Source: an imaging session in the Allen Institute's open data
# VIP cells in three visual areas surge during a film's first pass, then fall nearly quiet

A 30-second film was played ten times in a row to a mouse at the end of an imaging session. During the first pass, VIP interneurons in three visual cortical areas sustained one of their strongest bouts of activity in the 75-minute recording. Then the film looped back to its opening frame, and within three seconds most of the activity was gone. It never returned for a whole pass.

The same cells held two other surprises. They were suppressed by familiar pictures, yet their activity in the blank gaps between pictures revealed which picture was being shown. And although VIP cells are known as running cells, during sprints in front of a grey screen these peaked as the mouse slowed to a stop.

## The cells and the experiment

VIP cells are inhibitory neurons named for the vasoactive intestinal peptide they make. Other work has shown that they mainly inhibit somatostatin interneurons, which in turn inhibit pyramidal cells. Active VIP cells can therefore release the cortex from inhibition. Somatostatin cells inhibit VIP cells in return, so the two populations compete. In primary visual cortex, VIP cells favour weak stimuli and are suppressed by strong ones (Millman et al., eLife 2020).

This Allen Institute session followed VIP cells carrying the calcium indicator GCaMP6f in a six-month-old female mouse. Two depths, between 160 and 275 µm, were imaged together in each of three areas, about 11 times a second. Of 40 candidate cells, 31 gave clear signals: 10 in primary visual cortex (V1), 12 in the lateral area (LM) and 9 in the anterolateral area (AL). Activity is given as ΔF/F, the fractional rise in fluorescence above a cell's quiet level. The population read about 0.06 when the mouse stood still.

The mouse was head-fixed and free to run. After five minutes of grey screen it spent an hour on a change-detection task. One of eight natural pictures flashed repeatedly for 0.25 s, with 0.5 s grey gaps, and licking when the picture changed earned water. On 180 occasions a flash was omitted. Five more minutes of grey followed, and then the film. The pictures were the set introduced as novel during imaging, but the mouse had by now seen them in six earlier sessions. It caught 48% of changes in the first half hour or so and only 10% afterwards.

All measurements below come from this one mouse. The mechanisms are interpretations, since no other cell type was recorded and nothing was manipulated.

## The film's first pass recruits nearly every cell

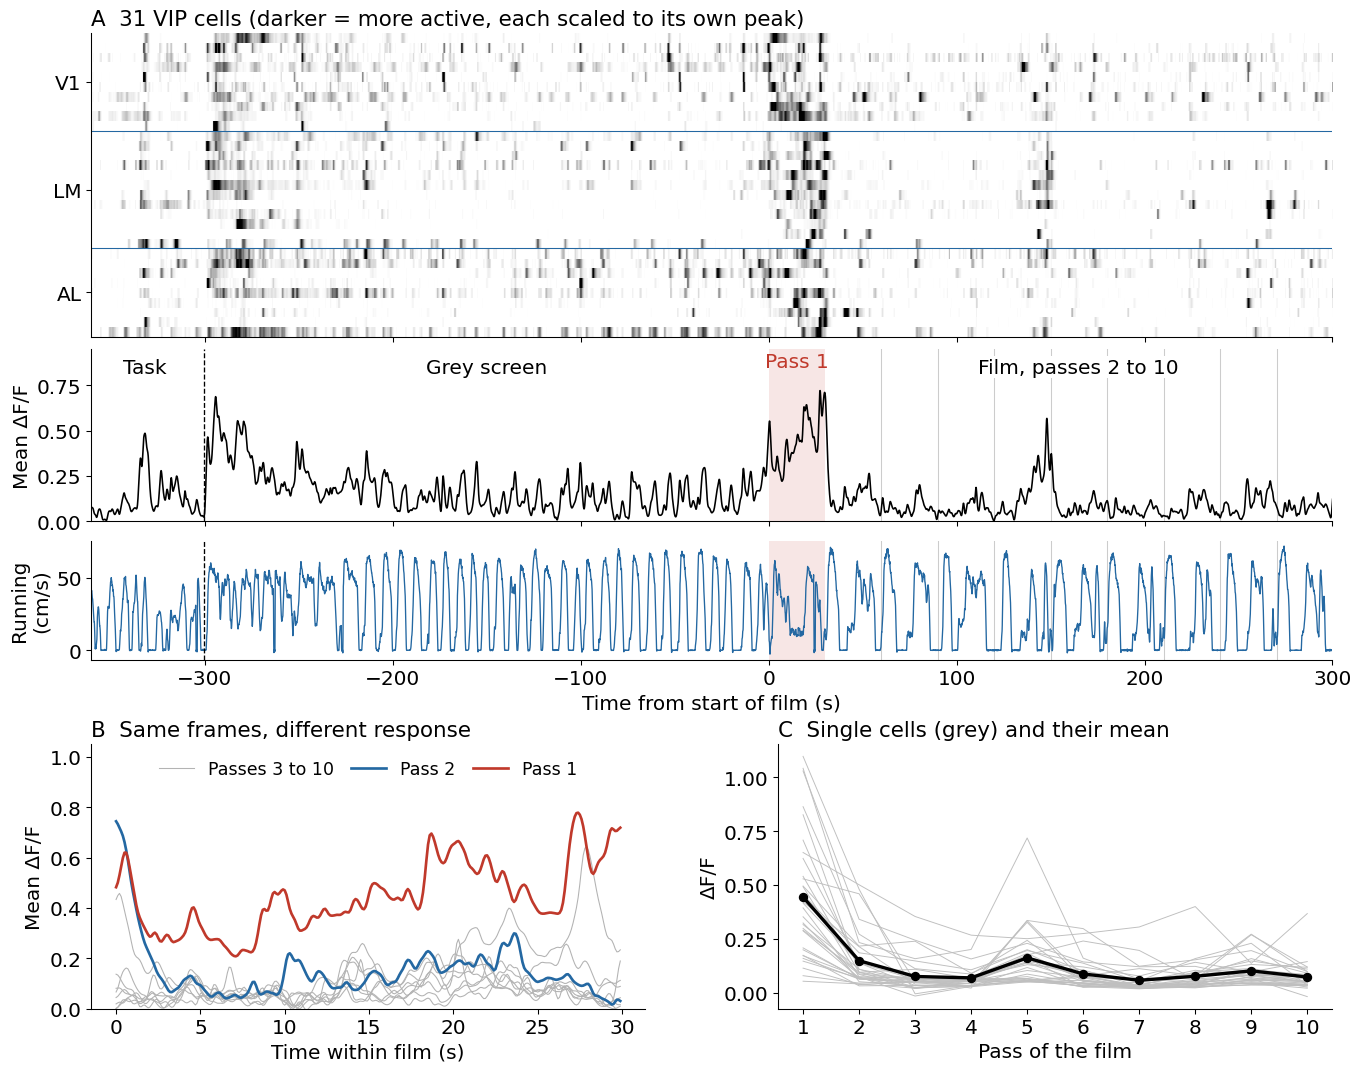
The figure shows the last eleven minutes of the session. Population activity averaged 0.44 on the first pass of the film, 0.15 on the second and 0.08 on the third. The nine later passes averaged 0.09. For 29 of the 31 cells, the first pass was the strongest of the ten. The effect was largest in LM (0.61 against 0.10, leaving out the first three seconds of each pass) and clear in V1 (0.35 against 0.10) and AL (0.34 against 0.08).

This was more than a startle at the film's onset. Activity grew from 0.34 in the first ten seconds to 0.55 in the last ten, and different cells peaked at different moments. The growth came mostly from LM, where all 12 cells rose and their average tripled. Nine of the ten V1 cells declined over the same period, from an area average of 0.41 to 0.27. In the final three seconds the population stood at 0.67. Two to five seconds after the loop it stood at 0.11. Calcium events, the sharp rises that indicate firing, had almost ceased after one second.

Part of this growth and collapse probably reflects the film itself, whose opening scenes were a weak stimulus. Later passes also climbed from their first ten seconds to their last, from 0.06 to 0.12. Even on the first pass, seconds two to five gave only 0.30. That is still nearly three times the level at the same frames one pass later.

Measured behaviour explains little of the difference between passes. The mouse averaged 27 cm/s on the first pass and 29 cm/s on the second. It paused less on the first pass, and its pupil was about 5% wider than on later ones. But at the same film frames, with similar speed and pupil size, activity was still 0.42 against 0.10. Removing all the glow from surrounding tissue left the result intact.

Later passes kept a sparse response. Seven cells repeated their time course from pass to pass with correlations of 0.34 to 0.72, each peaking between 15 and 26 seconds into the film. The mouse's running also became locked to the film (correlation 0.59 between passes), with a standstill near the tenth second on all nine repeats. Five of the seven cells stayed reliable once running and pupil were accounted for, so they probably respond to particular scenes.

Novel pictures are known to drive VIP cells, while familiar ones suppress them (Garrett et al., eLife 2020). The film raises the possibility of a similar switch after one viewing. Because the film routinely closes these sessions, the mouse had very likely seen it on earlier days, so what mattered may be whether it had been seen recently. One guess is that a modulatory or feedback input excites VIP cells while the scene is fresh, and that somatostatin cells take over once it repeats.

Three observations argue against reading this as pure recognition. Activity had already reached 0.39 in the second before the film began, as a run was ending. It partly returned in the last ten seconds of the fifth pass (0.32 against a usual 0.09), when the mouse also departed from its running routine, and collapsed again at the next loop. And the collapse at the first loop overlapped with a sprint. A change of internal state that the pupil reports poorly remains a real alternative, and the session holds only one first pass.

## After six sessions, the pictures act as familiar

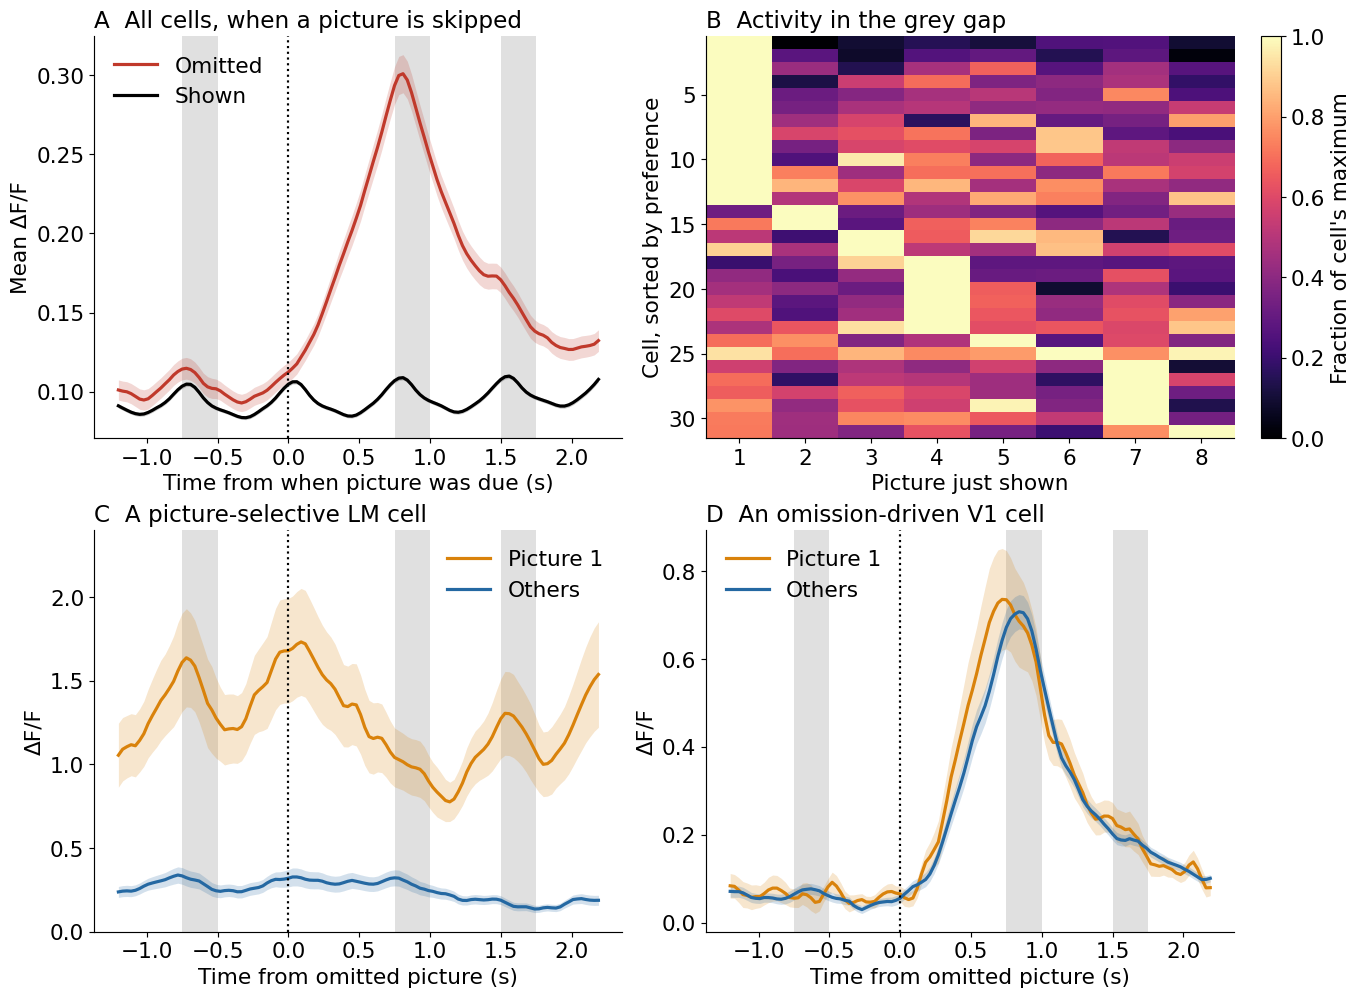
Grey bars in this figure mark pictures, and shading shows standard errors. During the task, the population's calcium events built up through each gap and dropped about fivefold within 0.2 s of the next picture. When a picture was omitted, the climb continued and steepened, until events reached about seven times their usual peak. Fluorescence rose from 0.11 to a peak of 0.30, reached 0.8 s after the picture was due, just as the next flash cut it off (panel A). Twenty-nine of the 31 cells took part, with a median rise of 0.11 and a largest rise of 0.78. No reliable difference between areas or depths appeared in this small sample.

This is the standard pattern for familiar pictures, here produced by the formerly novel set. It hardly depended on performance. The omission response was 0.18 while the mouse was working and 0.15 after it had largely given up. It was about twice as large during running as at rest (0.19 against 0.10).

The simplest mechanism is that each picture recruits inhibition onto VIP cells, which recover for as long as the screen stays blank. This requires no prediction of the missing picture. Electrical recordings from visual cortex in other mice doing the same task found firing that ramps linearly through an omission (Science Advances 2025, PMC12094227). The steepening seen here could reflect an added input, or simply the indicator's greater sensitivity to bursts of firing.

## The gaps carry the identity of the picture

Suppression by pictures did not make the cells indifferent to them. Late in the gap, fluorescence depended on which picture was repeating in 28 of 31 cells (panel B). Each cell's best and worst pictures, chosen on separate trials, gave average levels of 0.20 and 0.04. Preferences were stable between the two halves of the hour, with a median correlation of 0.82. Thirteen cells shared one favourite, called picture 1 here, but every picture was the favourite of at least one cell.

Averaged over a run of repeats, gap activity identified the picture in 78% of 265 runs held out for testing, where chance is 12.5%. A single gap sufficed 56% of the time. Each area alone reached 40 to 52% on whole runs. Running, pupil, gaze, licking and sideways brain motion together reached only 21%, and discounting them left the cells' score unchanged.

Calcium lingers, and fluorescence during the flashes identified the picture almost as well (74%). Calcium events place the signal more precisely. Those that began within the gap gave 12 selective cells and 42% correct, against 28% for those during the flash.

The clearest case was an LM cell at 275 µm, which reached 1.66 in the gaps after picture 1 and 0.03 after its least effective picture. Its fluorescence fell during each flash and rose in each gap. Yet when its favourite picture was omitted, it dropped by 0.52 while most other cells climbed (panel C). This cell needed the picture in order to fire after it, which marks its activity as a delayed response to the picture or to its ending.

The omission response itself was largely unselective, as reported before (Najafi et al., iScience 2025). The rise was 0.15 when a cell's best picture was skipped and 0.17 for its worst. It rode on top of the picture-specific level, so that on omission trials fluorescence identified the picture about as well at the peak as in the gap just before (41% against 39%). Panel D shows a V1 cell that was nearly silent in ordinary gaps and answered omissions of picture 1 and of the other pictures alike.

VIP cells thus seem to mix two signals in differing proportions. One is a picture-specific aftereffect, perhaps a rebound from tuned inhibition or input from pyramidal cells that fire when a picture ends. The other is a general drive that emerges when the blank lasts longer. If VIP cells disinhibit their neighbours, the pattern of disinhibition that greets each picture depends on the picture before it.

## The end of the task sets off a long surge

When the flashes stopped for good, the population began to climb at about the time the next picture was due, before the mouse started running. Activity averaged 0.41 over the next 30 seconds, against 0.12 in the last minute of the task, and rose in 29 cells. It took roughly 100 seconds to settle, as the first figure shows.

The mouse's average speed doubled too, but neither the grey screen nor running speed accounts for the size of this surge. Between 60 and 90 seconds after the task, the screen was the same and the mouse was running as fast (38 against 39 cm/s), but activity had halved to 0.19. The last three minutes of grey averaged 0.13.

The size of a cell's omission response did not predict its first-pass film response (rank correlation −0.17). One deep LM cell ignored omissions and gained 0.93 on the first pass, whereas a V1 cell gained 0.46 on omissions and only 0.04 on the film. The surge resembled both responses about equally (each near 0.4), but at different times. Its first ten seconds favoured the cells that answered omissions (0.64, against 0.20 for the film). The next twenty favoured the cells that answered the film (0.44, against 0.16 for omissions). Although it happened only once, this suggests that the surge began as a prolonged omission response and gave way to a slower signal for a change of situation.

## On a grey screen, the cells peak as a sprint ends

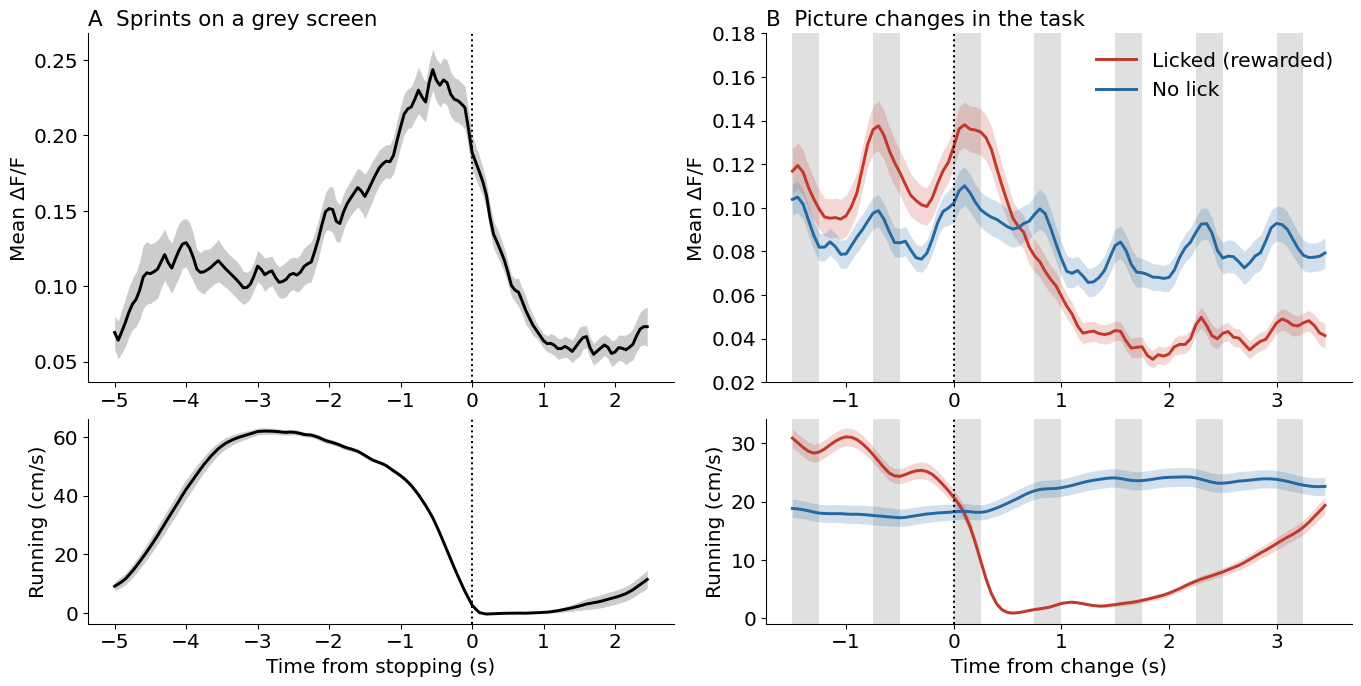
On the late grey screen the mouse fell into a regular rhythm, sprinting to about 60 cm/s and stopping every eight seconds. VIP activity did not follow its speed (panel A). The population stood at 0.11 at full speed and doubled to 0.22 in the last second before the stop, when speed averaged 28 cm/s. It then fell to 0.06 at rest. The late peak appeared in 23 of 24 sprints and was significant in 18 cells, with none showing the reverse, although four cells supplied over half of it.

The pupil was narrowing at the time, and the peak occurred without licking. Calcium events also roughly doubled, so it was not just the indicator lagging behind the sprint. Events were nearly as strong while the mouse accelerated, which made top speed the quiet part of the run.

The peak did not carry over to the task or the film. In 66 task runs that ended without licking, activity was 0.11 both at top speed and just before the stop. At matched speeds, slowing down did give more activity than speeding up during the task (0.12 against 0.08) and on the opening grey screen (0.19 against 0.14). But the task difference halved away from licks, changes and omissions, and fluorescence showed none during the later film passes. Over the whole task, the correlation between population activity and speed was only 0.14.

Locomotion is well known to activate VIP cells (eLife 2016, PMC5030095), and here too they were quietest at rest. But running acted more like a permissive state than a graded drive. The late peak could reflect an input tied to braking, one that builds over the seconds of a run, or a preference for moderate speeds. These stereotyped sprints cannot separate the three.

## A detected change is followed by suppression

A change of picture excited about a third of the cells briefly and weakly, by about 0.03. The larger effect was a fall (panel B). After 71 changes that drew a lick, nearly all of them rewarded, activity dropped from 0.11 to 0.04 over the following one to two seconds. Sixteen cells were significantly suppressed and two were excited. After changes that drew no lick, the drop was only 0.01 to 0.02.

Rewards excite VIP cells across much of the cortex in other tasks (eLife 2022, PMC9683790), so the sign here is notable. Much of it probably comes from the mouse halting to drink. Stops without licking lowered activity by about 0.035, and unrewarded licks by about the same, which is half the rewarded drop. The new picture may contribute as well. When the mouse ran straight through a change, activity fell by 0.02, whereas it rose by 0.02 over comparable repeats. Any excitation by reward was too small to overcome these effects.

## A shared fluctuation spans the three areas

The cells also rose and fell together for reasons that picture, running, pupil, licking and sideways brain motion did not explain. With those influences removed, 97% of cell pairs remained positively correlated from flash to flash. One common pattern carried 20% of the remaining variance, against 4% when the cells' records were shifted in time relative to one another.

Coupling was strongest locally. Correlations averaged 0.24 within an imaging plane, 0.17 between depths of one area and 0.14 between areas. They fell only slightly when all surrounding glow was removed. Vertical brain motion went unmeasured and could contribute, but the sparser calcium events showed the same order (0.09, 0.07 and 0.04). Six neighbouring cells in upper LM formed a tighter group, with correlations of 0.3 to 0.4 in both halves of the task, even though they favoured four different pictures. One V1 cell at 265 µm stood apart, with an average correlation of 0.02. It was also the most reliable follower of the film and among the most picture-selective cells.

A widely broadcast input, added to local shared input, would produce this arrangement. Acetylcholine is a candidate for the broadcast, though nothing here identifies it.

## What this suggests about the circuit

In this mouse, VIP cells stayed low during a steady stream of familiar pictures and during a looping film. They escaped for a fraction of a second when a picture went missing, and for tens of seconds when the task ended or the film began. These large episodes were shared across V1, LM and AL, while individual cells kept their own preferences for pictures and scenes. A plausible reading is that a common signal sets when VIP cells release the visual cortex from inhibition, and local visual input sets which of them do so. Whether the weak response after the film's first pass reflects memory or a change of state could be tested by following that pass with a different film.

